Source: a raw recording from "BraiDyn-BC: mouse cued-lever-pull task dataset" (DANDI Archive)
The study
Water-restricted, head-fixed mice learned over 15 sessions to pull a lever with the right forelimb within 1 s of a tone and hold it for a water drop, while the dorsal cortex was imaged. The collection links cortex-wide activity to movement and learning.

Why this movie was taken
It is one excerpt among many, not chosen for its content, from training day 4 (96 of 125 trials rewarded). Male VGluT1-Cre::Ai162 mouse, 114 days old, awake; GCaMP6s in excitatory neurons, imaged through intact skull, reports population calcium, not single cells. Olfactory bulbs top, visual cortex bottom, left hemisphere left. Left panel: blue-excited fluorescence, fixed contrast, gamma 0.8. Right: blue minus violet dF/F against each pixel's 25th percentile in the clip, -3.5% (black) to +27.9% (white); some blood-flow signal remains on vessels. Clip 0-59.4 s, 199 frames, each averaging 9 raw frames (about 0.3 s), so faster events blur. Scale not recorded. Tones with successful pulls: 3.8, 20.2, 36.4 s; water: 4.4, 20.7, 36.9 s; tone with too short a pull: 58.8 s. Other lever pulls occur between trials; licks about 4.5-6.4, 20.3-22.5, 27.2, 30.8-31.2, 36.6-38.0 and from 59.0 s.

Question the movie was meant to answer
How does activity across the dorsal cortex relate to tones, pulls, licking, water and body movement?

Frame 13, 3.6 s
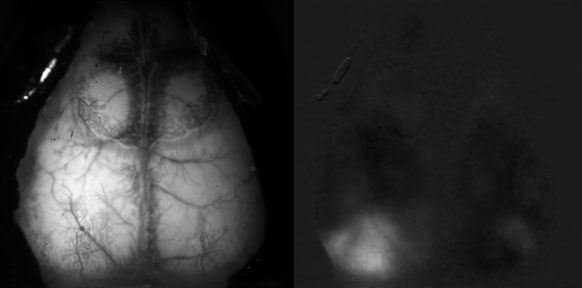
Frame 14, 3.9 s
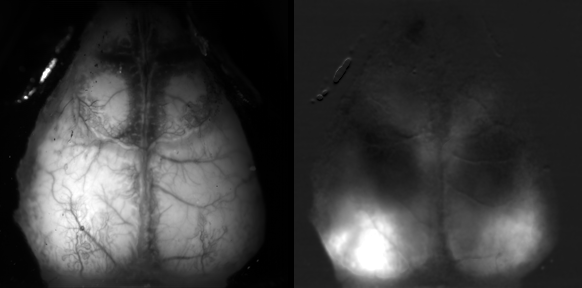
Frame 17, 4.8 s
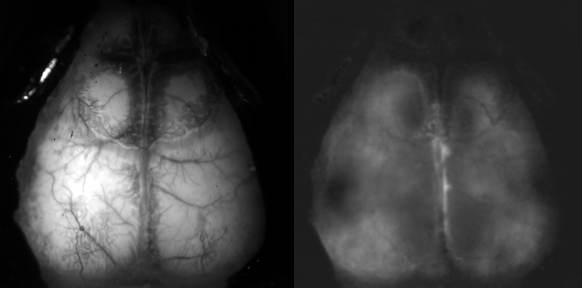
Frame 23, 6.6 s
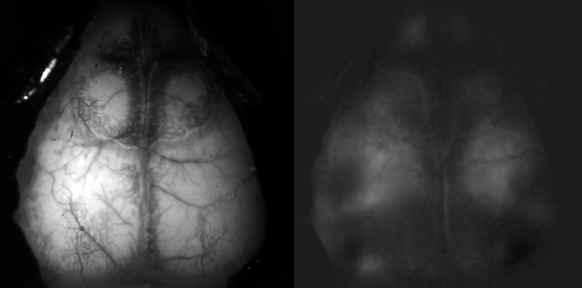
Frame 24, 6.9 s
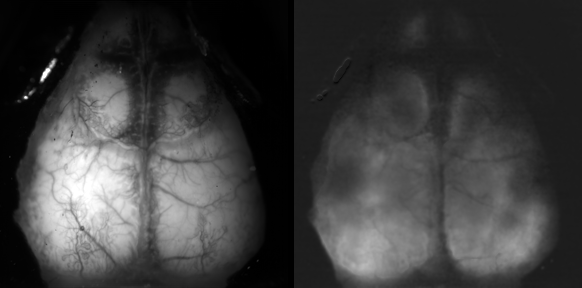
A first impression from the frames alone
Visual surges tend to coincide with a tiny image shift or reflection change that the load sensor may miss. Seen: in the sheets the outline at the skull-edge reflection appears in the dF/F at 3.6, 3.9, 6.9, 8.4, 8.7, 49.2, 50.7, 52.5 and faintly at 56.7 s, all with raised visual cortex. It is absent or nearly so in most quiet and sensorimotor frames, for example 16.8, 25.2, 45.6, 54.0 and 55.8 s, and in weaker visual frames at 15.0 and 35.4 s. An outline also appears at 59.4 s, when visual cortex is weak. The notes dismissed the shift as too small to create the signal, which is right, but its timing may still be informative. Inference: surges may accompany a small postural, ear, eyelid or facial change, or a resting head position reached when the mouse stops pushing. A room-light change could alter the reflection and drive visual cortex at once.

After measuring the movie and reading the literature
Brain activity probably fools the motion correction
In this clip the whole recorded image slides by up to a fifth of a pixel in 6 of 8 bursts of visual-cortex activity, most likely because the motion-correction software mistakes the changed brightness pattern for movement, so the slide is not evidence that the mouse or the light moved.

What could not be tested comes first: uncorrected frames, the authors' stored displacements and the face and eye videos were not available, so the cause below is inferred from a simulation and not seen directly.

The first reader noticed that when visual cortex flares, a faint outline appears at the skull-edge reflection, and suspected a small body movement, facial change or room-light flicker. The observation is right; the interpretation is not supported.

Measured in this clip, the whole picture slides up by about 0.1-0.2 px in 6 of 8 visual surges; the two exceptions are weak surges. Reflection, right holder edge and vessels move together (reflection vs vessels r=0.997), and the shift tracks visual dF/F at r=-0.84. Three frames shift down instead, with weak visual activity. Reflection brightness hardly changes, and the load sensor shows no relation.

Head and holder moving together should have been removed by rigid registration. The Methods say displacement was estimated from the calcium-dependent blue frames. Brightening the back of the brain moves the best match backward, and the correction would move the picture forward. A motionless mean image multiplied by measured activity gives this false shift. Negated, it predicts the observed one in 6 of 6 movies (r=0.78-0.91), with the right sign in 252 of 255 displaced frames, while another movie's activity does not (|r| at most 0.31). Here posterior activity alone is enough (r=0.83; r=0.22 without it). In 1,193 of 1,194 frames the picture sits within 0.05 px of the plain-correlation optimum, although high-passed correlation, blind to activity, confirms that the vessels are displaced.

The match is incomplete. Some predicted shifts are absent (8 of 31 frames here, 22 of 41 in #87), 17 of 55 displaced frames in #87 had almost no predicted shift, and visual activity explains slightly more than the prediction does. A small holder-vessel offset also correlates with visual activity, up to 0.013 px in y here, and a larger one in #61 day 12 overlaps licking. A minor real movement is therefore not fully excluded.

Across movies only 34 of 52 visual surges carry the upward shift, so the driver is front-back brightness balance; visual cortex dominates in this clip.

The shift is probably a by-product of cortical activity and is no independent evidence of movement or lighting. Whether surges accompany eye or facial changes stays open. The nearest paper opened shows the same mistake in fMRI (PMC12247554); high-pass filtering is a known remedy in one-photon imaging (PMC9265215). What is left as new is only its occurrence in these wide-field clips. Residual image shift here should not be treated as behaviour.

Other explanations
1. Real head or posture movement left in the image (about 4%). For: locked to surges; the residuals above. Against: rigid registration should remove joint motion of head and holder; frames sit at the plain-correlation optimum; sign and size follow brightness alone; load does not track the shift in this clip. Not excluded elsewhere: in #99 rest load vs |shift| is r=0.67, though load also follows visual dF/F (r=0.84). In #61 d12 holder and vessels separate by more than 0.05 px in x at 4.2-6.3, 12.0-12.9, 18.6-20.7 and 54.6-55.8 s, overlapping recorded licking, and that offset correlates with visual dF/F (r=0.49). Its cause is untested.
2. Room-light or reflection change driving vision (under 1%). Against: reflection brightness is flat (+0.17%); vessels shift equally; a light shield sat on the head-plate. No light-sensor trace was available.
3. Vessel dilation or dF/F gradients mimicking a shift (under 1%). Against: the non-brain reflection moves identically (r=0.997); high-passed correlation ignores simulated activity.
4. The shift creates the visual signal (under 1%). Against: 0.2 px cannot create smooth 10-20% dF/F (inference).
Separate and untested: surges may accompany eye, face or posture changes. The shift gives no evidence either way.

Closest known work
Nearest: PMC12247554 (opened at passages): in resting-state fMRI, global brain activity biases y and z motion estimates because activity is spatially asymmetric; it cites Freire & Mangin 2001 and Freire et al. 2002 for task activation. Same: activity pattern read as translation. Differs: fMRI. Left as new: only the instance in wide-field calcium stacks of this dataset.
PMC9265215 (opened at passages): miniscope registration errors reach 1.2 px on raw frames vs as low as 0.1 px after high-passing, which it says is integrated with NoRMCorre for single-photon data. Same: smooth fluorescence degrades registration and high-passing helps. Differs: blurred background, not shown to be activity-locked.
PMC9518861 (not opened, search summary): activity-independent channel for motion artefacts in traces; not registration bias.
PMC9010663 (opened at passages): mesoscale review; no mention in the passages seen.
PMC12307678 (opened at passages): source paper, ingredients only.

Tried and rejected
- Load sensor as cause: none in the main clip; #61 d12 |shift| r=0.32, p=0.08 (load vs visual r=0.54); #99 |shift| r=0.67 (load vs visual r=0.84). Not computed for the other three movies.
- Reflection brightness as a light monitor: flat.
- x-axis: too small and inconsistent.
- Holder edge in #78, #87, #99: failed the injection control, discarded.
- Step-size test: best spacing was not the expected one; rounding stays an inference.
- De-shifted-frame correlation (r=0.83-0.94): partly circular, not used as evidence.
- Could the processing of this movie have made it? Building the panels from authors' frames and averaging 9 frames adds no coherent displacement (inference), but averaging blurs 30 Hz steps and the 8-bit display limits precision. The proposed source is the authors' registration, upstream of this excerpt. Excerpting limits the claim to one minute per session.
- Not testable: 30 Hz frames, face and eye video, light sensor, uncorrected frames.

